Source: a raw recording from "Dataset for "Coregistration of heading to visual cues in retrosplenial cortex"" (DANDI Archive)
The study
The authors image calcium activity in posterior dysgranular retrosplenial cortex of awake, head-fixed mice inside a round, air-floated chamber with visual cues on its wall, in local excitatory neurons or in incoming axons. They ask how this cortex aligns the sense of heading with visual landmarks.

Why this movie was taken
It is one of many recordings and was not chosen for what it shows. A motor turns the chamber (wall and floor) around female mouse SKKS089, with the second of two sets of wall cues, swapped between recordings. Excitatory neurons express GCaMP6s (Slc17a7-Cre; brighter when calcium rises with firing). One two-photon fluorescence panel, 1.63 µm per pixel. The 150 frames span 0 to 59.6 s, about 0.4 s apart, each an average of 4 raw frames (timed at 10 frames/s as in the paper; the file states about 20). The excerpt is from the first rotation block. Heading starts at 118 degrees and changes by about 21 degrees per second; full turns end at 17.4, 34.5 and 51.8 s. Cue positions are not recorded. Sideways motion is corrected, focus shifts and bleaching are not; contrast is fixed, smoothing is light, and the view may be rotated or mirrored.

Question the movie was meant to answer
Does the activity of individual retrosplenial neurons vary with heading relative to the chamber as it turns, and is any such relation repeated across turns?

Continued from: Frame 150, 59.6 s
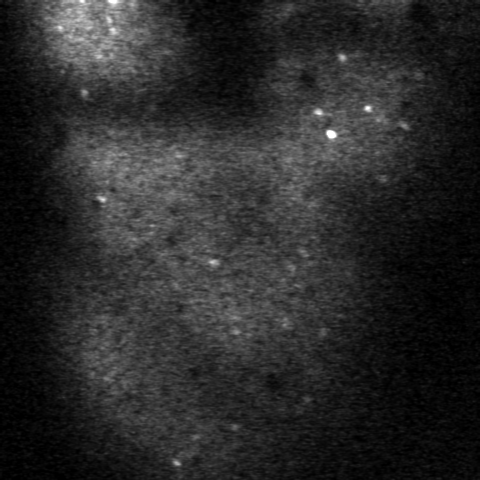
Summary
Excitatory neurons in dysgranular retrosplenial cortex combine landmark and head-direction signals. Spikes admit calcium, which GCaMP6s reports with a fast rise and slow decay, blurring responses over tens of degrees here. A sparse, changing set of cells was active throughout, while the neuropil stayed within a few percent of its mean for most of the clip, arguing against one wave of shared arousal. In the first turn, neighbours brightened out of step (3.2 to 6.8 s), two very bright cells faded separately (10.4 to 11.6 s), and three left-hand patch sources burst together (14.8 to 15.2 s). After headings began to repeat at 17.4 s, activity kept passing between cells: the lower-central pair exchanged activity (24.4 to 34.4 s), a top-left neuron came on at 18.8, 31.6 and 52.4 s, and the trio flared together again at 40.8 s. Some cells switched for tens of seconds: the lower-left one fell silent after about 45 s. Neighbours often changed in opposite directions, so most changes probably reflect spiking. Slow focus drift may contribute, and the tissue shifted slightly near 42 s, but not measurably at 38.0 s, when many weak sources rose together.

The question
The movie answers this partly. Individual activity clearly varies as the chamber turns, but no neuron responds dependably at one heading. The best candidate, a small cell below the neuron right of the patch centre, fired at roughly 190 to 255 degrees in three turns (from 4.0, 20.4 and 38.0 s) and stayed dark in the fourth. The upper inner right-hand cell brightened abruptly at 303, 302 and 285 degrees (8.8, 26.0 and 42.4 s), but also changed at other headings. The top-left cell overlapped in turns two to four and was silent in the first. The trio's joint bursts came about 180 degrees apart. Among about 200 sources, strong matches across the three full turns were no commoner than chance (two at p < 0.01, two expected); removing slow changes left a slight excess (five). In another recording from this mouse, the same comparison gave 15 against about 3, so such a clip can show repeats, although shared signals could add to that count. In freely moving mice about 12% of retrosplenial units were head-direction cells [PMC10932540], so few are expected here. Three full turns cannot exclude weak or broad tuning, nor separate heading from elapsed time or behaviour.

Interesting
1. The brightest right-hand neuron looks constant because its centre saturates, yet it weakens by roughly a third to a half near 12, 43.6 and 57 s and recovers each time. I am confident it is modulated, which argues against simple calcium overload, but the lows fall at different headings. Unsaturated traces with a check for nuclear filling and axial motion would show whether firing drives them.

2. Three left-hand sources brightened together near 15 s and again near 41 s, at opposite headings, and each also fired without the other two. Shared input to separate cells fits better than one cell's soma and dendrites. I am fairly sure of the coactivity, unsure of its cause. Volumetric imaging, and longer recordings with pupil and face video, could test whether it follows behavioural state.

3. Lower-central neighbours sometimes alternated (24.4 to 34.4 s), suggesting competition through local inhibition or simply independent firing. Both were active at 36.4 and 38.0 s, so confidence is low. Lagged correlations against shuffled data, then stimulating one cell while imaging the other, would test this.

